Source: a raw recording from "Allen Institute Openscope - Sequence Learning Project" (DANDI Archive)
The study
Head-fixed mice on a running wheel passively watch three 2 s greyscale natural movie clips (A, B, C) while two-photon microscopy images four visual cortical areas at two depths each. Random-order sessions come before and after training in the fixed order A-B-C. The project asks whether cortical neurons come to predict a learned sequence, and whether this is common to several areas.

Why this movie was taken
One of many recordings, not chosen for its content. Awake female mouse 688426 (145 days, Cux2-CreERT2;Camk2a-tTA;Ai93), first A-B-C training session on record, 13 min in, repeats 131-141 of 500. Anteromedial visual cortex (AM), 165 µm deep; GCaMP6f in upper-layer excitatory neurons brightens when a cell fires. Left: fluorescence. Right: dF/F against each pixel's median in this clip, 0% black to +52% white; flickering speckle is noise. 142 frames over 59.32 s, about 0.42 s apart, each averaging 4 raw frames, so fast events are blurred; motion-corrected, smoothed, 1.21 µm per pixel. C is on at 0 s; A starts at 0.8 s and about every 6 s after, B and C following at 2 s steps, with no grey gaps. Running (3 s means): about 24-36 s (5-21 cm/s) and 45-54 s (11-37 cm/s), otherwise 0-1.

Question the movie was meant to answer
Which cells, if any, change in fluorescence, when, and is there any relation to the clips or to running?

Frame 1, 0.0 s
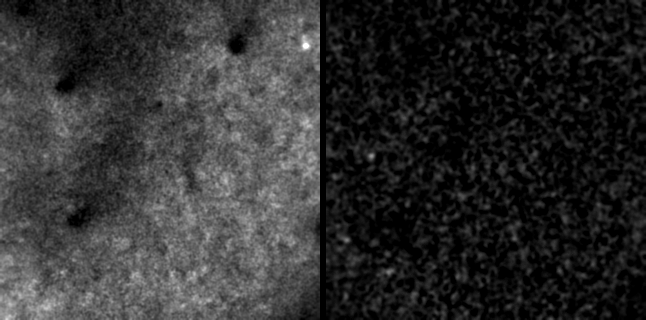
Upper-layer excitatory neurons of area AM, a higher visual area, lie here in a mesh of dendrites and axons. When one fires, calcium enters through voltage-gated channels and binds GCaMP6f, which brightens within tens to hundreds of milliseconds and fades more slowly. Visual input reaches AM largely from other visual cortex and the thalamus, and in mouse visual cortex generally, running and arousal can raise or lower responses. The experiment asks whether cells follow particular clips, come to anticipate the next one as A-B-C repeats, or change with running.

The network is mostly quiet now, late in clip C with the mouse still. Diffuse neuropil supplies most of the fluorescence and few cell bodies stand out from it, as expected if most cells are near resting calcium. Blood vessels carry no indicator and probably account for the compact dark spots, while broader dim zones are probably shadows of vessels nearer the surface. One spot near a vessel is very bright in raw fluorescence but absent from dF/F, so it is steadily bright rather than newly active. A small point on the opposite side is modestly above its median, perhaps a cell or process with raised calcium; one frame cannot tie it to clip C.

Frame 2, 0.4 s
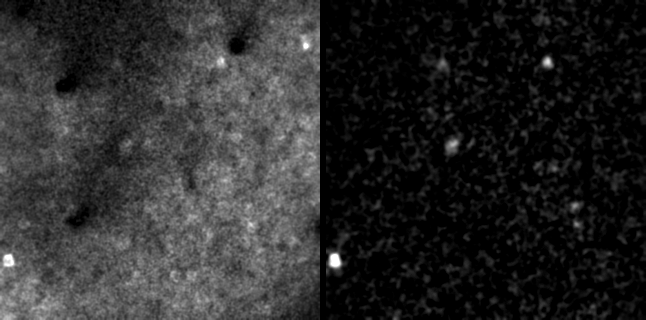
A sparse handful of neurons has just fired, each probably with a short burst of spikes, while the neuropil around them stays near baseline. The strongest is a cell body at the edge of the field, which went from unseen to at least the 52% ceiling within one frame. In raw fluorescence it has a dimmer centre, as expected for GCaMP6f, which is largely kept out of the nucleus. A second cell beside a vessel and a broader, weaker one near mid-field also rose, with fainter spots elsewhere. Scattered cells changing against steady surroundings argue against tissue movement or a general arousal effect, and the mouse is still, so running is not the trigger.

This is late in clip C, just before A. The cells could be responding to C's final images, anticipating A, or firing spontaneously; repeats must decide. The earlier small point has gone, so it was either brief or noise.

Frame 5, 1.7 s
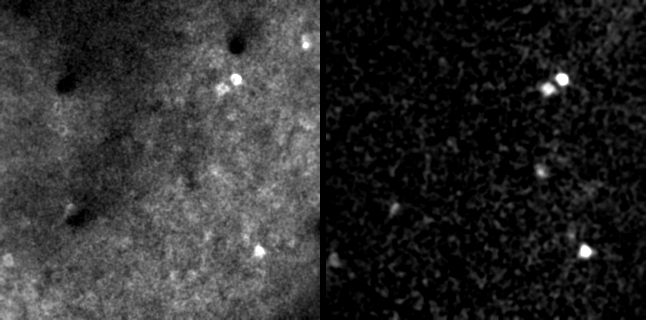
Activity has passed from one small set of neurons to another as clip C gave way to A. The edge cell's calcium was already falling when A began at 0.8 s and is now near baseline, and the neuron beside the vessel faded over the same period. This fits short bursts of firing followed by calcium extrusion and GCaMP6f unbinding. The mid-field cell did not simply decay: it weakened, brightened more strongly at about 1.3 s, then dropped almost to baseline, so it probably fired again.

Now, about 0.9 s into A, three compact, probably somatic sources are strongly raised. Two are close neighbours below the vessel, one of them already faintly raised a frame earlier; the third is far away. A weaker central cell rose too. Their delay is longer than a typical visual onset latency, so later images in A are a better candidate than the switch itself, though spontaneous firing remains possible. The mouse is still, and the neuropil shows no comparable rise.

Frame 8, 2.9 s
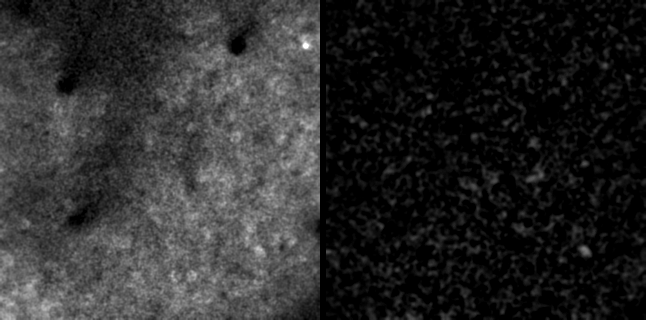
The A-related activity has died away in stages, leaving the network almost silent as B begins (about 0.1 s in, too early to judge any response to B). Of the two neighbours below the vessel, one lost most of its signal by 2.1 s. The other was still strong then and nearly gone at 2.5 s, so it probably fired more spikes or fired later; the dF/F ceiling hides their true peaks.

The distant cell did not just decay. It weakened at 2.1 s, then rebounded strongly at 2.5 s, which needs new spikes. A neuron right beside it, barely raised at 1.7 s, lit up with it, its darker centre marking a cell body. By 2.9 s that partner had faded and only a weak residue remained in the first.

These neighbours may share input driven by images about 1.7 s into A, though one coincidence could be chance. If the clip drives them, the pair should return near 8.5 s. The mouse is still, and the neuropil shows no matching rise.

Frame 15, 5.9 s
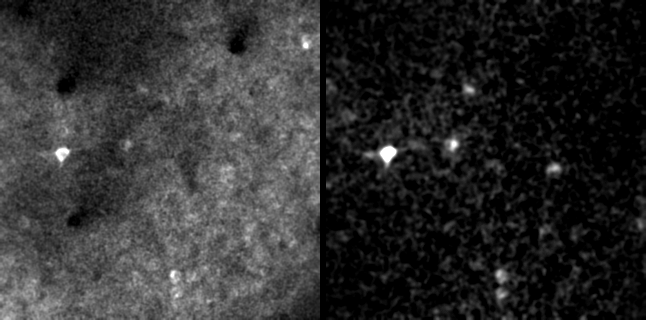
Clip B passes with little firing in this patch of AM, and clip C brings two brief, separate groups of active neurons. The distant cell's residue from A clears by 3.4 s, when only weak, scattered sources rise. From 3.8 to 4.6 s the network is nearly silent, so B drives few of these cells on this pass.

By 5.0 s, about 0.2 s into C, a few cells are raised, most strongly one near a corner. Their firing may have begun before the switch, so a late-B or anticipatory origin cannot be excluded. Nearly all their signal is gone by 5.5 s, suggesting few spikes.

At 5.9 s, 1.1 s into C, a second group is active. One neuron between two vessels passes the ceiling and faintly shows thin processes, probably dendrites, consistent with a strong burst. The mid-field cell is not the one active at 5.0 s but a close neighbour, and it lies exactly where a cell fired at 0.4 and 1.3 s. It has therefore fired late in one C, early in A and mid-C, which fits no single image. The mouse remains still, so running is not needed. Clip-locked firing would bring this group back near 11.9 s.

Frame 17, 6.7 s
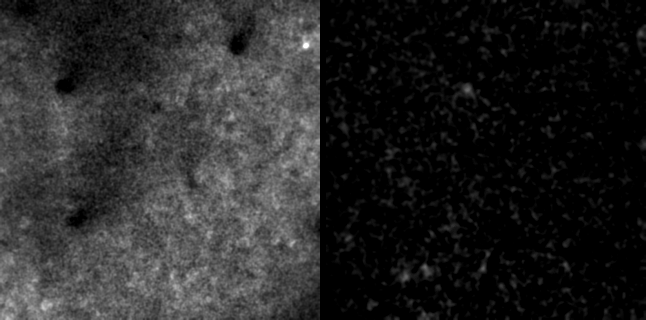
The late-C group falls silent one cell at a time, leaving the patch almost inactive at 6.7 s, about 0.1 s before A. By 6.3 s the paired cells far below and the mid-field cell have lost most of their signal. The strongest neuron is still bright but below the ceiling, its processes no longer distinct, as expected when firing slows or stops and calcium is cleared. The upper cell brightened slightly, so it probably fired later or for longer, and it alone keeps a weak residue at 6.7 s. Such staggered offsets suggest cells driven by different moments of C, or independent spontaneous firing, rather than one shared burst. A slight focus shift may exaggerate the last drop, since the background dims too.

The edge cell that fired strongly at 0.4 s shows no comparable rise one cycle later. That weakens a reliable late-C or anticipatory response, though one miss could be trial-to-trial variability. The mouse is still.

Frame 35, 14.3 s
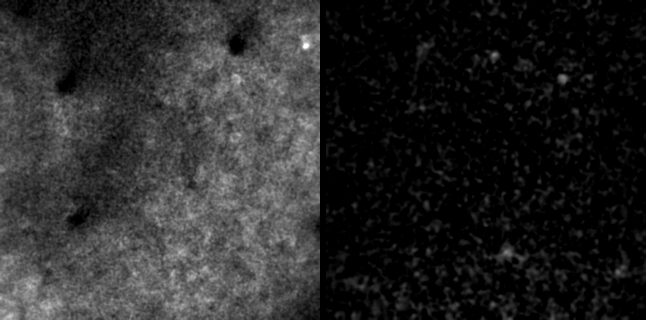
One neuron just below a vessel now shows a repeating link to a clip. It is past the dF/F ceiling at 8.0 s, 1.2 s into A, having already been near it at 7.6 s, and is back at baseline by 9.3 s. In the next A it is again near or past the ceiling at 13.5-13.9 s, so its weak signal at 14.3 s is the tail of another strong burst, not a weaker response. It occupies the same place as one of the pair at 1.7 s, so it has fired in all three A passes.

A second, dimmer cell at the nearby edge also follows A, but earlier: it rises weakly at 7.2 s and more strongly at 13.0-13.5 s, 0.2-0.7 s into the clip. Its order relative to the first cell suggests the two prefer different images in A.

Elsewhere, small sets of cells replace one another. A cell at another edge fires strongly just as B begins at 8.8 s, too close to the switch to assign, and a cell just above the lower vessel is weakly raised late in B. The strong C neuron of 5.9 s shows no comparable rise at 11.8 s, which weakens clip-locking for it. The mouse is still, and the neuropil stays near baseline, so running is not needed.

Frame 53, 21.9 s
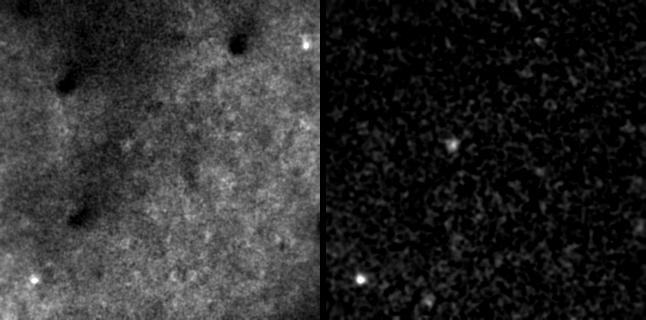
The neuron below the vessel returns for a fourth A, joined by the earlier-firing edge cell, so two cells now follow this clip. At 19.4 s, about 0.6 s into A, both are raised together with the close neighbour that fired in the first A. The vessel cell peaks at 19.8 s, and the pair is back at baseline by 20.6 s, which fits short bursts. The neighbour was absent in the second and third A passes, so it responds far less reliably. Each rise of the vessel cell began about 0.6-0.9 s into A, which favours a visual response to A's early images over anticipation carried from C.

Other clips recruit different cells. One near the top fires at 15.1 s, 0.3 s into B, and the cell just above the lower vessel is weakly raised again late in B. A mid-field cell active at 5.0 s returns at 16.8 s, again around the B-to-C switch. A lower cell passes the ceiling at 17.2 s in C and an edge cell fires at 18.5 s. At 21.9 s, 1.1 s into B, the mid-field cell that fired at 0.4, 1.3 and 5.9 s fires again, so it keeps no steady clip phase, and a very compact source near a corner reaches the ceiling. Running is not yet reported.

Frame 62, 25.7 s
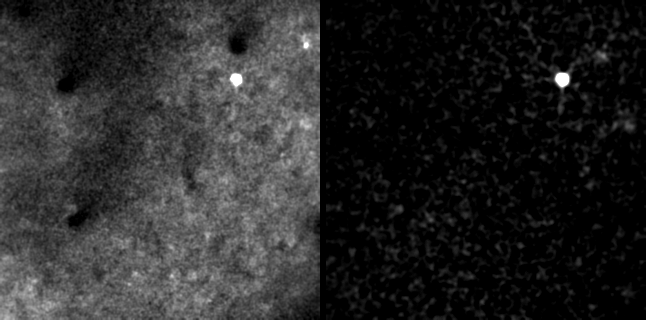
The neuron just below the upper vessel answers A for a fifth time with its longest burst so far, just as running has begun. It is undetectable at 24.4 s, clearly raised with a darker centre 0.4 s into A, and far past the ceiling at 0.9 s. By then thin processes, probably dendrites, radiate from it, which suggests sustained spiking and dendritic calcium entry. It is the same cell as in earlier A passes, since it lies at the same place.

The second A cell, at the nearby edge, also returns on time: it peaks at 25.2 s and has almost faded by 25.7 s. Its earlier, shorter response again separates it from the vessel cell.

Running starts around 24 s, so clip and locomotion now overlap. Running may have prolonged the vessel cell's response, but a neuropil still near baseline argues against network-wide activation.

Before that, the two neurons of 21.9 s fell silent by 22.7 s, and the cell just above the lower vessel was weakly raised late in B for a third time running. During C, one cell beside the lower vessel fired briefly at 23.6 s and another near the upper vessel at 24.0 s, around running onset. A cell beside the steadily bright spot rose late in C and faded as A began, as it had around 12.6-13.0 s.

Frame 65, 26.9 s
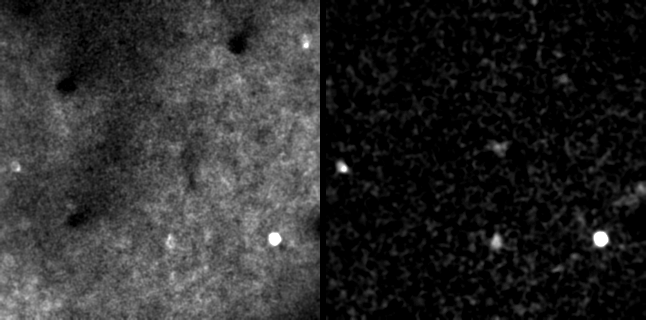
Activity passes from the early-A neuron below the vessel to a different scattered set as A ends, while the mouse runs. The A neuron's dendrites are no longer distinct by 26.1 s, although its soma is still at the ceiling. The soma then fades to a faint residue by 26.9 s, so firing probably stopped around 26 s and calcium was cleared. Its burst ended during A although running continued, so running alone does not sustain its firing.

A distant neuron, undetectable through the first 26 s, is strongly raised at 26.5 s, 1.7 s into A, and past the ceiling at 26.9 s. A cell near the opposite edge, also quiet until now, follows it more weakly. Both rose before B began at about 26.9 s, so B itself cannot have started them. Late-A images, anticipation of B or running could be responsible. The distant cell that fired 1.7 s into the first A lies about 23 µm away and is a different neuron. No earlier A drove the present cell, so the clip alone does not explain it, and the running bout that began about two seconds earlier is a good candidate.

A third neuron and fainter sources appear only at 26.9 s, too close to the switch to assign. The neuropil shows no clear sustained rise, so running has not visibly raised activity across the patch.

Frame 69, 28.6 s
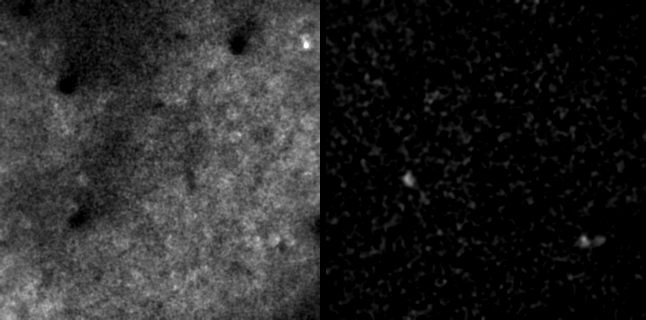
The group that began firing around the A-to-B switch winds down during B, although the mouse is still running. The strongest distant neuron stays past the dF/F ceiling until 27.8 s, drops well below it at 28.2 s and is nearly gone by 28.6 s. This fits a large burst around the switch followed by calcium clearance, though some spikes early in B could have prolonged it. The cell near the opposite edge fades sooner, by 27.8 s, and the third neuron of 26.9 s has nearly gone by 27.3 s, so its activity was brief.

Close to the strong cell, one neighbour is raised at 27.3 and 27.8 s, and another emerges at 28.6 s as the strong cell fades. They take turns, so this is not one shared burst.

By 28.6 s, 1.8 s into B, the neuron just above the lower vessel has also risen. It was weakly raised at about the same point in the three previous B passes, still and now running, so a response to late-B images is likely; anticipation of C cannot be separated, because C always follows. The neuropil stays near baseline, so running still produces no visible patch-wide activation.

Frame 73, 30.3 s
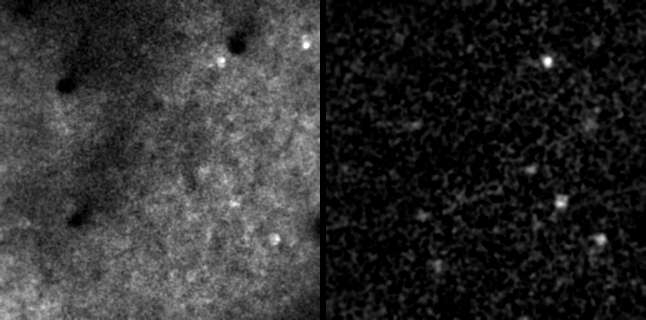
The distant neuron that burst around the last A-to-B switch fires again during C, while other neurons fire briefly around it. It was nearly silent at 28.6 s, when a close neighbour was weakly raised, and past the ceiling at 29.0 s, about 0.2 s into C. It faded by 29.9 s, then brightened again at 30.3 s, which needs new spikes rather than slow calcium decay. Other close neighbours peaked between, so these cells were not firing as a unit. Having now fired in A, B and C within four seconds, after 26 s of silence before and just after running began, this neuron follows locomotion better than any clip.

Elsewhere, an upper mid-field cell and one at the bottom edge rose at 29.0 s, the edge cell that first fired at 26.9 s returned at 29.4 s, and a mid-field cell rose at 29.9 s. Each lasted about a second or less. At 30.3 s, 1.5 s into C, a neuron beside the upper vessel comes close to the ceiling. It is the vessel-side cell that fired 1.6 s into C at 0.4 s, but it was quiet late in the C passes between, so it is at most an unreliable late-C cell. The neuropil brightens slightly at 30.3 s without a sustained rise.

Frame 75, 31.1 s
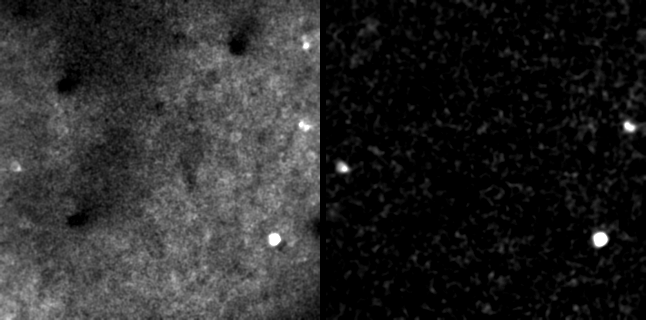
The distant neuron that became active with running turns weak late-C activity into another strong burst before A begins at 30.9 s. It was already modestly raised at 30.3 s. By 30.7 s its soma is past the ceiling and faint processes, probably dendrites, extend from it, which suggests many spikes with calcium entering the dendrites too. A cannot have started it, and since its earlier bursts fell around the A-to-B switch and in early C, running is a better common factor than any image. At 31.1 s the soma is still past the ceiling but the processes are lost. Firing may have slowed, since thin dendrites usually clear calcium faster than the soma, though a small focus shift could hide them.

The vessel-side cell and the other neurons of 30.3 s fade almost at once, so their bursts were short. Two cells at opposite edges are newly bright at 31.1 s, about 0.3 s into A. One is the edge cell that has risen in the first 0.7 s of every A since 7.2 s, still or running, so an early-A response is well supported for it. The other fired at 26.9 and 29.4 s too, in the same running bout but at other clip phases.

The A-active neuron below the vessel is not evident yet, as expected this early in A. The mouse is running, and the neuropil shows no sustained rise.

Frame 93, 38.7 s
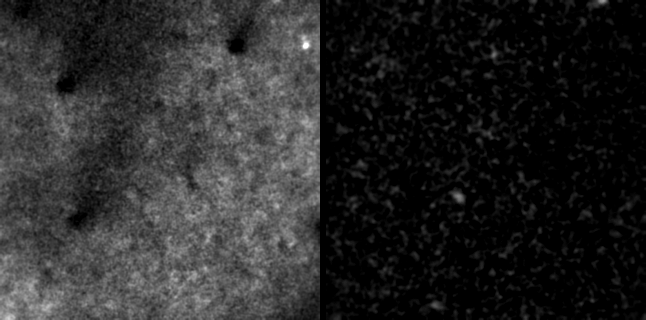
The neuron below the upper vessel and the earlier-firing cell at the field's edge complete a sixth and a seventh A pass, so both follow early A reliably. The vessel cell is near the ceiling at 31.6 s, 0.7 s into A, and its weak signal at 32.4 s is the decay. It is past the ceiling again at 37.4-37.9 s. The edge cell peaks at 31.1-31.6 s and at 37.4 s, each time starting before or falling before its partner. Running ended around 36 s, so neither needs locomotion.

The distant running-period neuron dims at 32.0 s, is near the ceiling again at 32.4 s and stays past it to 33.7 s, from late A into B, so it fired anew. It is weak by 34.5 s, rises moderately once more at 36.6 s, and is silent by 38.7 s with the mouse still. Its activity fits no single clip and fades with the end of the bout.

The cell above the lower vessel is raised late in B for a fifth pass in a row. From 35.3 to 37.0 s, through C, a neighbour of the upper vessel stays active for nearly two seconds and a corner cell for over one, and both start early in C. By 38.7 s only weak sources remain, and the neuropil never clearly rose.

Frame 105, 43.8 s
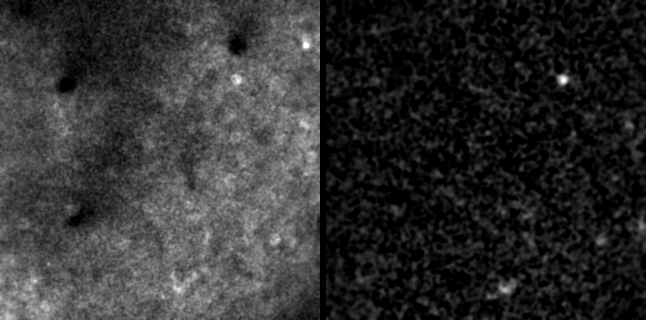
The neuron just below the upper vessel returns for an eighth A pass in eight, this time out of near silence. It shows no rise at 42.9 s, about 0.1 s into A, is raised at 43.3 s and stronger at 43.8 s, though weaker than on most earlier passes. Its firing therefore most likely began after A started, which favours a response to A's early images over anticipation carried from C. The early-A edge cell fires with it, strongest at 43.3 s. The running bout begins only around 45 s, so locomotion is not needed.

From 43.3 s the whole patch also brightens, by about 6% at 43.8 s. This could be an arousal-related neuropil rise before movement, but because it is nearly uniform, and dark vessels brighten too, a focus or brightness change cannot be excluded.

Before that, the upper cell that fired early in B at 15.1 s was weakly raised 0.3-0.7 s into B, undetectable at 40.4 s, then near the ceiling 0.4 s into C, so it fired twice. The cell above the lower vessel was again weakly raised late in B. The mid-field cell that had marked the B-to-C switch at 5.0 and 16.8 s did so again at 40.8-41.2 s. All were back at baseline by 42.1 s, consistent with short bursts.

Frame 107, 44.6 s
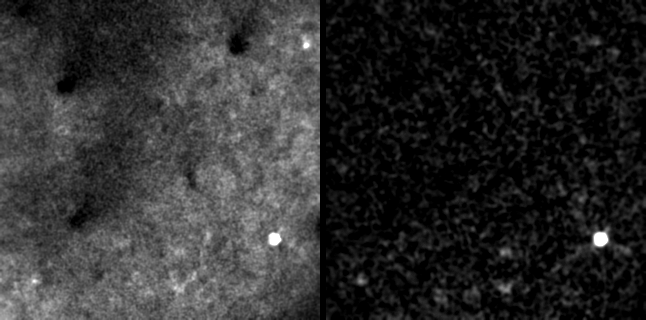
The early-A neuron below the upper vessel fades before A ends, and the distant neuron active in the first running bout then fires another very large burst. The early-A cell, strong at 43.8 s, is only a trace by 44.2 s, which fits few spikes, though a small focus shift could sharpen so fast a loss. At 44.2 s two lower neurons are raised, one partly ring-shaped as expected of a soma with a dim nucleus. One of them also rose 1.1-1.5 s into A near 14, 32 and 38 s, so it may prefer later images in A but misses many passes. By 44.6 s it is a weak residue and the other has gone.

The distant neuron, faint at 43.8 s and not clearly raised at 44.2 s, is far past the ceiling at 44.6 s, with short processes, probably dendrites, suggesting many spikes close together. This is 1.8 s into A, so B cannot have started it, and late-A images cannot be excluded because its first burst came at the same phase. It had been silent since about 37 s, while the mouse stood still, and it returns just as running is about to begin. Arousal or motor preparation before movement is therefore the likelier common cause.

The whole patch is also still 5-7% brighter than usual at 44.2 s and falling by 44.6 s, which is either arousal-related neuropil activity or an optical change.

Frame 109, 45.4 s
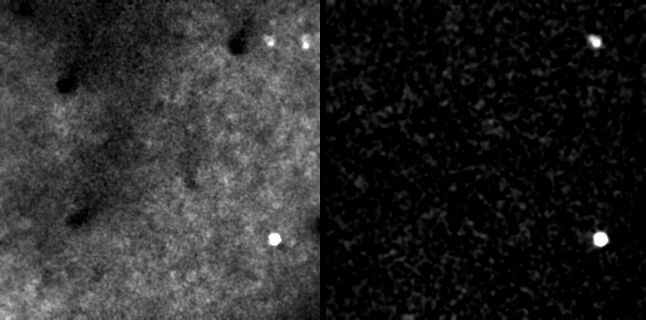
Firing in this patch narrows to two neurons as B begins and running starts, around 45 s. The distant neuron, which was also active through the first running bout, is still far past the ceiling at 45.0 s with short stubs of process visible, so it probably kept firing across the switch. By 45.4 s, 0.6 s into B, its soma is marginally smaller and the stubs are lost, which suggests firing is slowing. It is still past the ceiling, so ongoing spikes and slow clearance of a large calcium load cannot be separated.

A neuron to the side of the upper vessel, only faintly raised at 44.6 s, is near the ceiling at 45.0 s and stays there at 45.4 s. If that faint signal was real, its firing began just before B, and B's first images or running onset may then have strengthened it. It showed no such burst in earlier B passes and was only weakly raised during the previous running bout, so the clip alone is a poor explanation.

The weak lower sources have gone, and the patch-wide brightening of the past two seconds has faded to normal by 45.4 s. Running itself is therefore not accompanied by a sustained neuropil rise.

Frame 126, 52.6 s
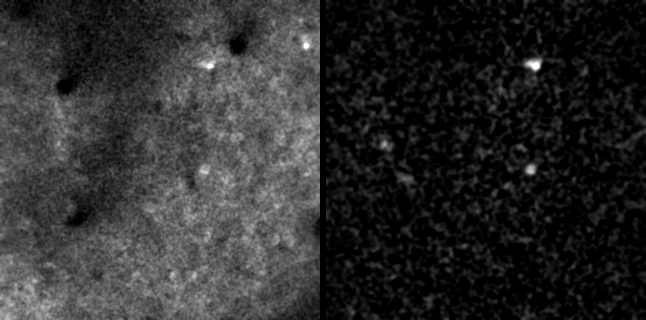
The distant, running-related neuron fires three more bursts during this bout, while other cells join only briefly. Its calcium has cleared by 46.7 s. It is past the ceiling again at 47.1 s, just into C, so its moderate signal at 48.0 s is decay rather than a new rise. It is past the ceiling once more at 48.8 s as A begins, undetectable at 50.1 s, then past the ceiling at 50.9-51.3 s in B. Each return needs new spikes.

Because this firing spans A, B and C, no single clip explains it. Running is the best predictor, but the cell pauses while running continues, so it does not simply report movement.

Both A cells return for a ninth pass. The edge cell fires at 49.2 s and the neuron below the upper vessel at 49.6 s, 0.7 s into A, with a residue at 50.1 s. The vessel cell's response is its weakest so far, about half the size of most earlier ones. It has been weakening since 43.8 s, before running, so running alone need not be the cause.

In early C an upper mid-field cell that also rose at the start of C at 29.0 s fires. At 52.6 s, late in B, a neuron near the upper vessel reaches the ceiling with a short process, probably a dendrite, and a mid-field cell is moderately raised. The neuropil shows no clear sustained rise.

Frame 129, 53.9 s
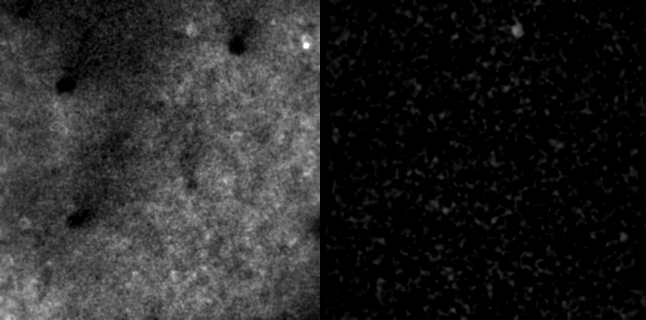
Firing passes to new neurons as B gives way to C, while the mouse runs. The vessel-side and mid-field cells of late B are both lost by 53.0 s, suggesting brief firing. By then, only about 0.2 s into C, an upper neuron and one in the central dim zone are past or at the ceiling, each with a short process, probably a dendrite. Neither was evident at 52.6 s, so a response to C's first images is plausible, but frame averaging leaves room for firing just before the switch.

The central cell has faded by 53.4 s. It is the cell that marked the B-to-C switch at 5.0, 16.8 and 40.8 s, so its link to this moment now rests on at least four passes, still and running. The upper cell stays past the ceiling at 53.4 s, so it probably fired longer or more strongly, and is a weak residue by 53.9 s, though a general dimming may exaggerate the loss.

The upper cell is also the one that fired 0.4 s into C at 41.2 s, but it fired early in B at 15.1 s as well, so it is not tuned to C alone. Running still brings no sustained neuropil rise.

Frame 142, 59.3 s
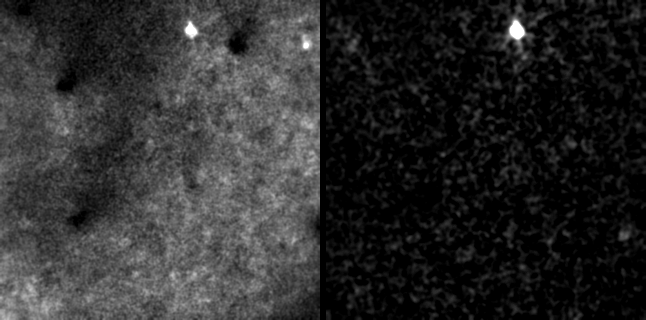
The last cycle brings both A cells back, now with the mouse still again, while the upper neuron fires around all three clip onsets. The early-A neuron below the upper vessel is undetectable at 54.7 s, just before A, and raised at 55.5-56.0 s, 0.7-1.2 s in. With this it has fired in all ten A passes, although its last three responses were the weakest. The edge cell rises only weakly. A weak source at 56.4 s lies some 20 µm from the neighbour that shared two earlier A passes, so it is not that partner.

The upper neuron's signal from the previous C clears by 54.7 s. It then rises moderately at 55.1 s as A begins, reaches the ceiling at 57.2 s, 0.3 s into B, and is fading by 57.6 s when a mid-field cell is brighter. It is lost by 58.5 s. At 59.3 s, 0.5 s into C, it is far past the ceiling with a short process, probably a dendrite, so it fired a very large burst. It therefore responds early in B as well as in C on this cycle, which argues against early-C tuning.

The cell above the lower vessel is again weakly raised late in B. The distant running-related neuron stays silent. Across the minute, activity stays sparse, without sustained patch-wide activation by running. Repeated responses alone cannot show sequence prediction.

